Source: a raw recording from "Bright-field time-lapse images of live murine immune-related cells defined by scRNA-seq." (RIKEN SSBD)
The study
The depositors filmed single live mouse cells in bright field, isolated them with an automated cell picker and profiled them by single-cell RNA sequencing, which gave each cell its type. One set covers three cell lines; the other covers primary peripheral blood mononuclear cells (CD4+ T, CD8+ T and B cells).

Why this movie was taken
It is one of many recordings collected to pair the appearance of a live cell with its sequenced type, and was not chosen for any event. It shows one primary CD4+ T cell; any other cell in view is of unknown type. No treatment, stimulus or control is recorded; medium, temperature and substrate are unknown. There is no fluorescent marker: grey levels are optical contrast and depend on focus. Nikon Ti2-E inverted microscope, 20x objective, one focal plane; 30 frames, 1 min apart, 0 to 29 min. The field is a 32 x 32 µm crop, enlarged 4x from 100 x 100 pixels (0.08 µm per pixel as shown), so fine detail is limited. The crop appears to be re-centred on the cell in each frame (inferred), so travel cannot be read from position. Contrast is fixed; no frames were dropped or averaged.

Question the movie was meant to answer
What do the shape, outline and internal texture of this cell look like over 29 minutes, and do they change?

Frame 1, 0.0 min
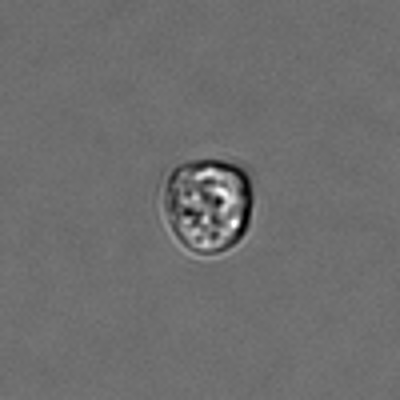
A single CD4+ T cell, identified by its transcriptome, sits alone in the medium with nothing visible to contact. In a resting murine T cell the nucleus, with much condensed chromatin, fills most of the volume, leaving a thin rim of cytoplasm for mitochondria and a few vesicles. Beneath the membrane, a cortex of actin and myosin, tied to the membrane by ERM proteins, keeps the cell compact. In other work, chemokine or antigen-receptor signals loosen this cortex and drive actin growth on one side, so the cell polarises, with a leading edge and a trailing uropod. With no recorded stimulus, this movie asks how much shape and texture vary in this cell on their own.

At the start the cell is compact and unpolarised: about 7 by 7.5 µm, as expected for a small, probably resting lymphocyte, with no lamellipodium, uropod or blebs. Its outline is continuous but not quite circular, with a flattened side and a blunt taper opposite, so the cortex may be under slightly uneven tension or weakly attached. The coarse mottling inside probably combines chromatin clumps and overlying organelles, which bright field cannot separate. The intact, sharply refracting border argues against lysis, though one frame cannot show how active the cell is.

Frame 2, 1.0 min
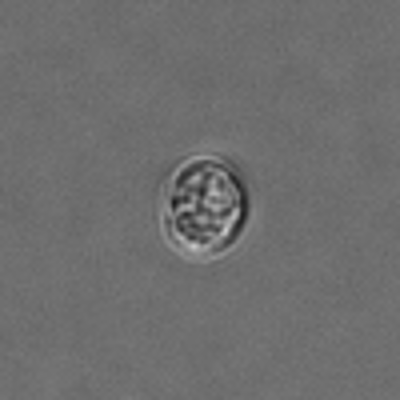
The T cell has changed from a flat-sided shape to a smoother oval within a minute, so its outline is not fixed. The flattened side now bulges into a curve, and the cell is slightly longer and narrower, without a clear gain in size. Small local changes in actomyosin tension could do this, since the cortex can turn over its actin within tens of seconds. A weakly attached cell that rolled or tilted would also present a different profile, and two frames cannot separate these.

A paler margin now separates the mottled interior from the outer edge, mainly at the tapered end and along one flank. It could be organelle-poor cytoplasm beside an off-centre nucleus, or an early broad protrusion. However, contrast has dropped and the border has changed character all round, which suggests a focus shift, so neither the margin nor the new internal pattern is firm evidence of cytoplasmic or chromatin rearrangement. No distinct leading edge or uropod has formed.

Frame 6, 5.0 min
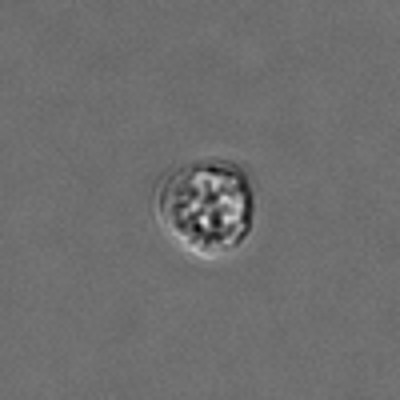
The T cell has lost its elongation without becoming polarised: the oval is gone by 2 min, and the cell then stays nearly round, about 7.5 µm across, with only slight corners and flats by 5 min. This fits a contractile cortex pulling a small deviation back toward a compact shape, though an oval cell turning end-on would look similar.

The pale margin seen at 1 min did not grow into a leading edge. A pale border stays on the same side of the cell from 2 to 5 min while the interior changes, as expected if uneven illumination or refraction brightens that side, so it is not evidence of a protrusion. Only the thin line outside the flank comes and goes; it is faint again at 5 min and could be a brief ruffle, a tilt or focus.

The mottling inside differs so much from minute to minute that no clump can be followed. Condensed chromatin usually shifts little within a nucleus over a minute, so the whole cell or its nucleus is probably turning, with organelle movement and focus adding to the change. The cell keeps a closed, refractile border and forms no blebs, so nothing suggests death.

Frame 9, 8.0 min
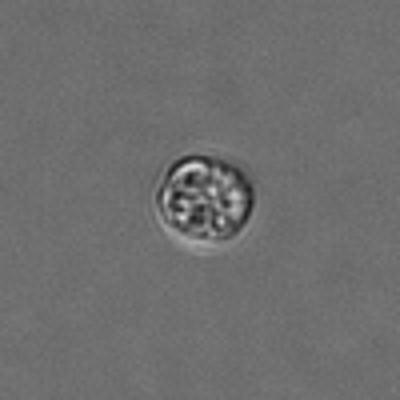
The T cell keeps reshaping its edge in small, short-lived ways without settling on a front or a rear. By 6 min one side draws out into a blunt corner next to a flattened flank; by 7 min that corner has rounded off, and at 8 min a low, smooth bulge occupies a different part of the edge. Deviations that fade within a minute or so and reappear elsewhere fit local fluctuations in cortical tension better than stable polarity, in which actin growth would keep favouring one side. A turning, slightly irregular cell could give the same sequence.

Beneath the 8 min bulge lies a smooth, clump-free crescent, probably a pocket of cytoplasm between membrane and nucleus. It is too shallow to call a bleb, and refraction at a curved edge could contribute. The thin rim seen at 5 min did not become a protrusion. At about 7 by 7.6 µm, the cell shows no clear swelling or spreading, and its mottling still cannot be tracked.

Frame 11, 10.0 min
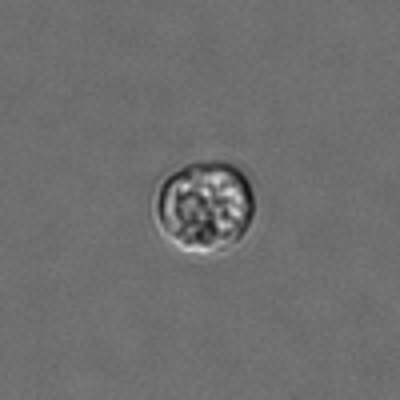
The T cell keeps changing which part of its edge bulges, still without choosing a front. The 8 min bulge has flattened by 9 min, when the same side looks shallowly indented. A bright arc now lines the dark-edged flank about a quarter-turn away, but that flank carried a similar bright strip at 2, 4 and 7 min, so it probably reflects directional shading and not a new pocket of cytoplasm.

At 10 min a clear crescent lies off the shaded axis, about a sixth of a turn from the 8 min site. Cytoplasm may have pooled at a neighbouring part of the cortex that yielded, or a slowly turning cell may have carried the same pocket round; the frames do not separate these.

By 10 min the cell is rounder, about 7.2 by 7.7 µm, with a slight notch between two smooth arcs. The clumped interior sits away from the clear flank, probably an off-centre nucleus with organelles. The edge opposite the notch looks ragged, but focus differs there, so it is not evidence of ruffling. The cell has neither spread nor clearly swollen.

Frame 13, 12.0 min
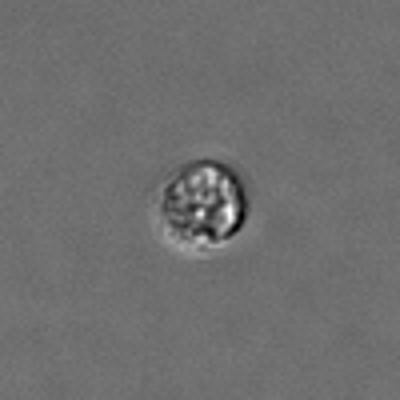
The T cell continues to deform locally, and by 12 min it looks more asymmetric than before, though not convincingly polarised. At 11 min it is still nearly round. The clear pocket on the flank has thinned, and a shallow bulge bounded by a notch appears on the opposite side. A minute later that bulge has merged into a smooth arc with a bright strip beneath it, so it too was short-lived, as expected if the cortex yields and re-tightens within about a minute.

At 12 min the opposite side has a flattened shoulder and a faint, uneven fringe beyond the mottled body, with an indentation beside it. The fringe could be a thin ruffle or an early lamella, but a tilted cell with that side out of focus would look similar. The well-defined body is narrower, about 6.7 µm, but the blurred edge prevents calling this shrinkage. A real front should persist on the fringed side in later frames.

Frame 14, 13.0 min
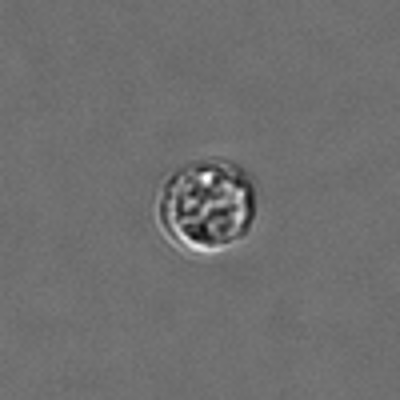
The T cell has returned to a nearly round shape, about 7.5 µm across, so the asymmetry at 12 min did not develop into polarity. The uneven fringe has given way to a smooth, closed contour, and the flattened shoulder and indentation are gone. A growing lamella should have persisted or extended there, so the fringe was more likely a brief ruffle or a tilted, defocused edge. The recovered width also argues against real shrinkage at 12 min.

A narrow rim now follows the formerly fringed side, between the outer edge and the clumped interior. It could be thin cytoplasm around the nucleus, but parallel lines also arise from diffraction at a curved edge. Roughly opposite, a small, shallow bulge sits beside a notch, probably another local yielding of the cortex. The interior has become a coarse, maze-like pattern with a bright spot near the edge, too different from before to follow individual clumps; turning and refocusing are likelier than chromatin reorganising within a minute.

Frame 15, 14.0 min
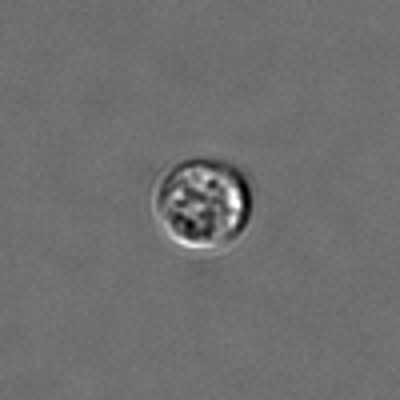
The T cell has smoothed out the last local bulge and stays round and unpolarised, about 7.5 µm across. The shallow bulge seen at 13 min has merged into a continuous arc, leaving only a slight kink where the notch was, as expected if cortical tension pulls a small outward deformation back in within a minute. No lamella has grown on any side.

The narrow double rim along the opposite flank has also faded, while the edge beside the former bulge now has a thicker dark band with a bright strip inside it. The same flank carried a similar band and strip at 2, 4, 7, 9 and 12 min while the rest of the cell changed, so directional shading that varies with focus explains it better than a layer of clear cytoplasm.

Inside, a coarse dark patch stays on the same side in both frames, but that side is often the darker one, and the finer pattern matches no better than in frames many minutes apart. The patch therefore does not show that chromatin or organelles held still, and the cell may have turned within the minute.

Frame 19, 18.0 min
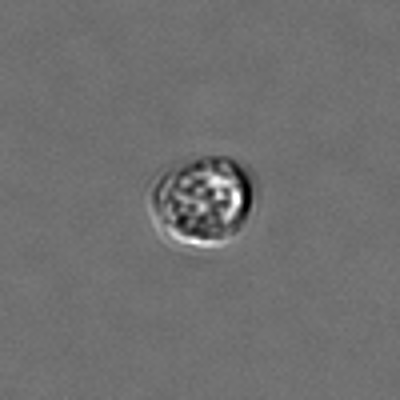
The T cell goes through another round of local deformation and recovery, still without a lasting front. At 15 min one flank fades into a faint fringe beside a narrower body. By 16 min the outline is lobed and indented, but at 17 min the cell is smoothly round again, about 7.4 µm across. This quick rounding suggests the cortex is still contractile, although the 16 min frame also has low border contrast, so focus or tilt may exaggerate its lobes.

At 18 min a shallow bulge with a narrow clear crescent beneath it, bounded by a notch, gives a profile of about 7.4 by 7.8 µm. It is probably cytoplasm pushed out where the cortex has yielded, but a tilted cell could look similar.

The bright strip and dark patch largely keep their sides while the mottling between them changes, as expected of directional shading and not of organelles or chromatin held in place.

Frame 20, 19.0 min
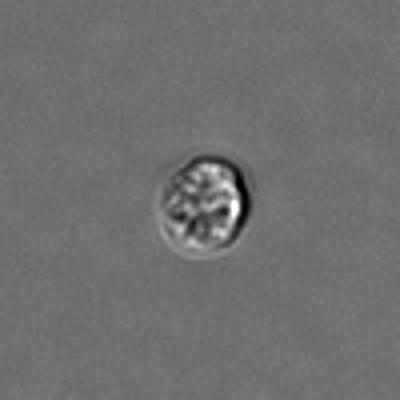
The T cell remains about as elongated as at 18 min, but its long axis has swung by roughly 50 degrees, giving a blunt oval of about 7.1 by 8.0 µm. The flank that bulged is now flatter and its clear crescent is gone, while a smooth rounded cap, set off by a slight shoulder, forms one end. An irregular oval cell that turned within the minute would look like this without any change of shape. Cortical tension could also have drawn in one flank and moved cytoplasm toward the ends. The frames do not favour either, and neither needs a gain in volume.

The opposite end has only a faint rim beyond the mottled body. The bright border there at 18 min has dimmed, so focus or tilt has changed, and the rim is not good evidence of a lamella. Neither end is clearly a front or a uropod.

The mottling is coarser and cannot be matched to the earlier clumps, so it cannot show whether the cell turned. The bright strip keeps its side, which supports directional shading as its main cause.

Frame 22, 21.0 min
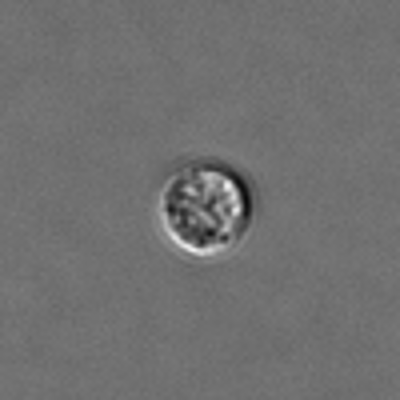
The T cell has undone the 19 min elongation and rounded up again over two minutes, so that oval was another passing deformation and not the start of polarity. At 20 min the rounded cap and shoulder are gone, but one flank shows a faint fringe beyond the mottled body and a small fold or notch beside it. By 21 min a smooth, closed edge has replaced both, and the cell is about 7.5 µm across. A lamella should have persisted on the fringed flank, so a brief ruffle or a tilted, defocused edge is likelier. The return to a round profile fits a cortex that still contracts, although an oval cell turning end-on could contribute.

A narrow, smooth grey wedge now separates the mottled interior from part of the edge, possibly a shallow cytoplasmic pocket. A pale, straight streak crosses the interior; it could be a gap between chromatin clumps or an overlying organelle, and it cannot be traced to earlier frames.

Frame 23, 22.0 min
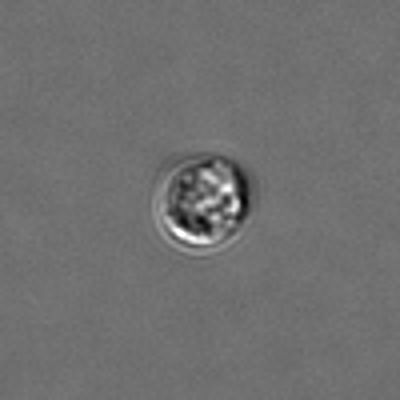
The T cell has left its round profile again within a minute, with a blunt corner at one end of the dark-edged flank and a flatter edge running away from it. This is probably another local imbalance in cortical tension, with the cortex yielding slightly at the corner. A turned, irregular cell could look the same, and no lamella or uropod has formed.

The smooth wedge seen at 21 min has largely gone, and clumped material now lies closer to that edge. If it was a cytoplasmic pocket, it was short-lived, like the earlier crescents. The pale streak cannot be identified with any of the new bright patches, so it gives no reliable measure of turning.

A pale line now runs outside the well-defined body along the opposite flank. Because a fainter parallel line was already there and border contrast has risen, defocus or diffraction explains it better than new membrane spreading, and the cell shows no clear change in volume.

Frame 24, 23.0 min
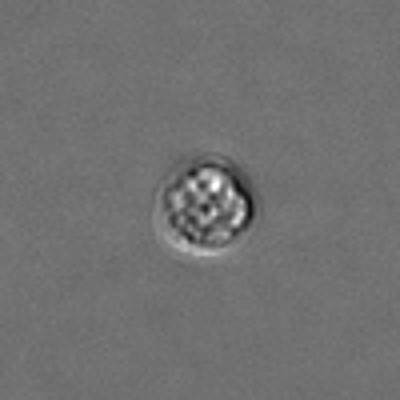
The T cell has given up the blunt corner seen at 22 min and bulges a little further along the same flank. A smooth, shallow bulge now meets the rest of the edge at a notch, with a narrow bright crescent beneath it. As before, the cortex has probably yielded briefly here and let cytoplasm push outward, since the bulge is broad and stays continuous with the cell body, unlike a detached, rounded bleb. A slight roll that brought a different part of an uneven surface into profile could look the same.

The interior now shows finer, more even mottling, and the large dark patch has gone. The bright strip has dimmed and lies outside the sharply outlined body, which argues against a cytoplasmic pocket and for refraction at a different focal level. The pale margin around that side and the faint arc at the adjacent end are therefore poor evidence of a lamella. The sharp body is about 6.8 µm across, but the defocused rim rules out reading this as shrinkage.

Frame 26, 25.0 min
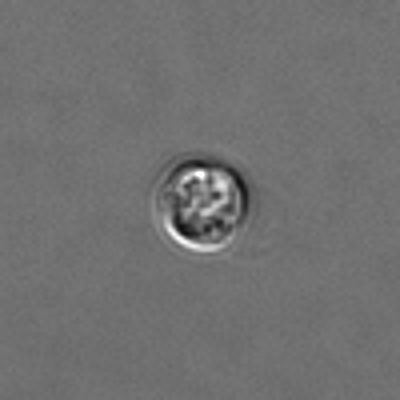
The T cell has pulled in its 23 min bulge and may now be extending a thin, clear sheet or blister from one side. By 24 min the body is nearly round, about 7.6 µm across, so the narrow profile at 23 min was not shrinkage. At the same time, a very faint arc appears up to about 3 µm beyond the edge, and it is still there at 25 min. It is confined to one side and not concentric with the body, so a diffraction ring is unlikely.

The arc could bound a flat, actin-driven lamella, or a dilute bleb where membrane has lifted off the cortex. Its low contrast suggests few organelles inside, but out-of-focus material nearby could look similar. Two frames do not establish polarity.

At 25 min the body is slightly smaller in profile, about 7 by 7.4 µm, with a shallow notch between two arcs and a step where the border nears the faint arc, probably from uneven cortical tension. The border elsewhere remains closed and refractile, which argues against lysis.

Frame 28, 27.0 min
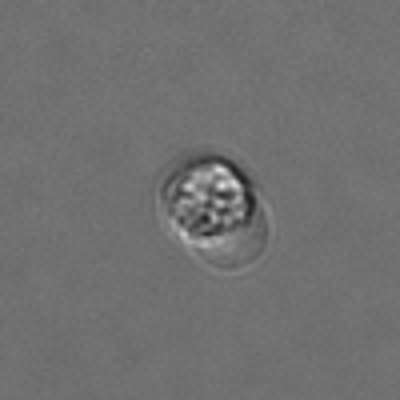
The T cell now carries a large, clear, domed protrusion, more likely a bleb than the flat lamella I also considered for the faint arc at 24 and 25 min. At 26 min a smooth, closed outline bulges about 3.7 µm from one side on a base nearly as wide as the cell. By 27 min it lies about an eighth of a turn around the edge and stands just under 3 µm high, so it already looks smaller. Either the cell turned, or the membrane detached further on one side and resealed on the other. A thin lamella sweeping sideways is less likely with so round a dome, but no actin signal excludes it.

Its interior nearly matches the medium at 26 min and is slightly darker in its outer part at 27 min, so it probably holds dilute cytosol that entered where membrane came off the cortex. The nucleus and organelles stay in the mottled body, still about 7 µm across.

In T cells with weakened actin nucleation, blebs expand in about 19 s and retract in about 32 s [PMC7028084]. If this is one bleb, visible for three minutes, cortical repair is slow, perhaps from stress or early injury; at one frame a minute, it could also be successive blebs. Chemokine-stimulated T cells also bleb before they polarise [PMC4686857], so blebbing alone does not mean damage. The outline looks closed, so rupture is not shown.

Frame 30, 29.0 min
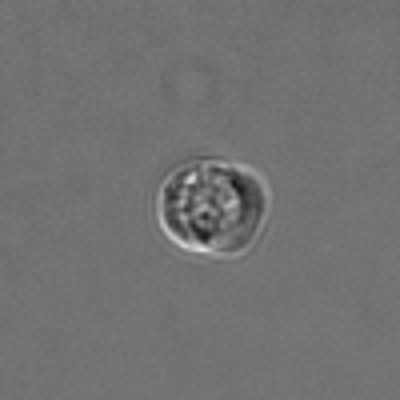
The T cell's bleb looks much shallower when the recording ends, either because the cell is drawing it back or because the cell has turned. At 28 min the bleb is still broad and domed, as high as at 27 min, but fine granular material now lies across its base, probably small organelles or cytoplasm entering behind the fluid, or part of the body overlapping it. By 29 min only a crescent about 1.5 to 2 µm wide remains along one flank, and the longest span of cell plus bleb has dropped from about 11 to between 9 and 10 µm.

Actin and myosin reassembling under the detached membrane could drive such retraction. The crescent is also darker and more textured than the clear dome at 26 min, as if cytoplasm had filled it. But a bleb turned toward the viewer would look shallower too and overlap the body, and the body's mottling is dimmer at 29 min. The changed border shows that focus has shifted as well.

Some clear pocket has been visible since 24 min, five minutes in all, as one lasting bleb or several in turn. If this is retraction, it weakens my suggestion of early injury without excluding stress. The outline remains closed, and across 29 minutes the cell changed shape repeatedly without establishing a lasting front or uropod.

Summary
A resting CD4+ T cell is mostly nucleus, held compact by a contractile actomyosin cortex tied to the membrane. Where the cortex weakens, internal pressure can push cytoplasm outward; renewed contraction can draw it back.

From 0 to 23 min this cell stayed about 7 to 8 µm across while its outline changed slightly and recovered repeatedly. It was oval at 1 min and rounder by 2 min, and shallow bulges or clear crescents came and went (8, 10, 11, 13, 18 and 23 min), mostly within a minute or two. Local cortical yielding or tumbling of a slightly irregular, unattached cell could each give this sequence; neither needs a stable front. At 18 to 19 min the long axis swung by about 50 degrees with little change in elongation, as simple turning would do.

From 24 min a faint arc appeared on one side, and at 26 min it was a clear dome about 3.7 µm high, probably a bleb of dilute cytosol. It stood just under 3 µm high at 27 and 28 min, and by 29 min a crescent of 1.5 to 2 µm remained, from partial retraction or because the cell turned. No lasting leading edge or uropod formed, and lysis was not seen.

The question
The movie answers this partly. The cell's outline clearly changes: it is flat-sided at 0 min, rounder with a clear flank pocket at 10 min, notched and bulging at 18 min, blunt-cornered at 22 min, and carries a dome at 26 to 28 min that is reduced at 29 min. Until 23 min these are small departures from a nearly round shape, though larger than in another CD4+ T cell and a B cell filmed the same way; the dome is the one large change.

The cell's coarse internal mottling looks different in almost every frame, and most neighbouring frames match no better than distant ones. Rotation, organelle movement and focus cannot be separated, so chromatin rearrangement is not shown. A dark-edged flank with a bright strip inside it recurs on the same side, and the opposite side has a pale border, so these are probably directional shading and not cell structure. Swelling is also unresolved, because a profile is not a volume.

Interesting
1. The cell showed a large, clear bleb in every frame from 24 to 29 min. Blebs in T cells with weakened actin nucleation expand and retract in under a minute [PMC7028084], so this is either one unusually lasting bleb or several caught at one frame a minute. A lasting bleb could mean weak membrane-cortex attachment, osmotic or light stress, or early injury; T cells also bleb soon after chemokine [PMC4686857]. A CD8+ T cell from the same plate showed similar faint arcs from 23 min while elongating and rounding repeatedly, so such arcs need not mark a dying cell. I am fairly confident of a bleb, less so that no lamella contributes, and unsure of its cause. Imaging membrane, F-actin and phospho-ERM every few seconds with a viability dye, at different light doses, would test this.

2. The bleb shrank in profile and its pocket darkened, while granular material lay across its base (28 to 29 min). The cortex may have reassembled and pulled the membrane back. Confidence is low, because turning or overlap looks similar. Fast 3D imaging of myosin and actin, with and without a ROCK inhibitor, would distinguish these.

3. Before the bleb, the cell's shallow bulges appeared and faded, so cortical tension may fluctuate without a polarity signal. Several (11, 13 and 23 min) lay on the same dark-edged flank, where optical contrast makes bulges easiest to see, so their spread around the edge is uncertain. Confidence is low to moderate, because tumbling could mimic them. Holding cells gently in microwells and comparing them with and without chemokine would show whether a signal fixes the site of yielding.

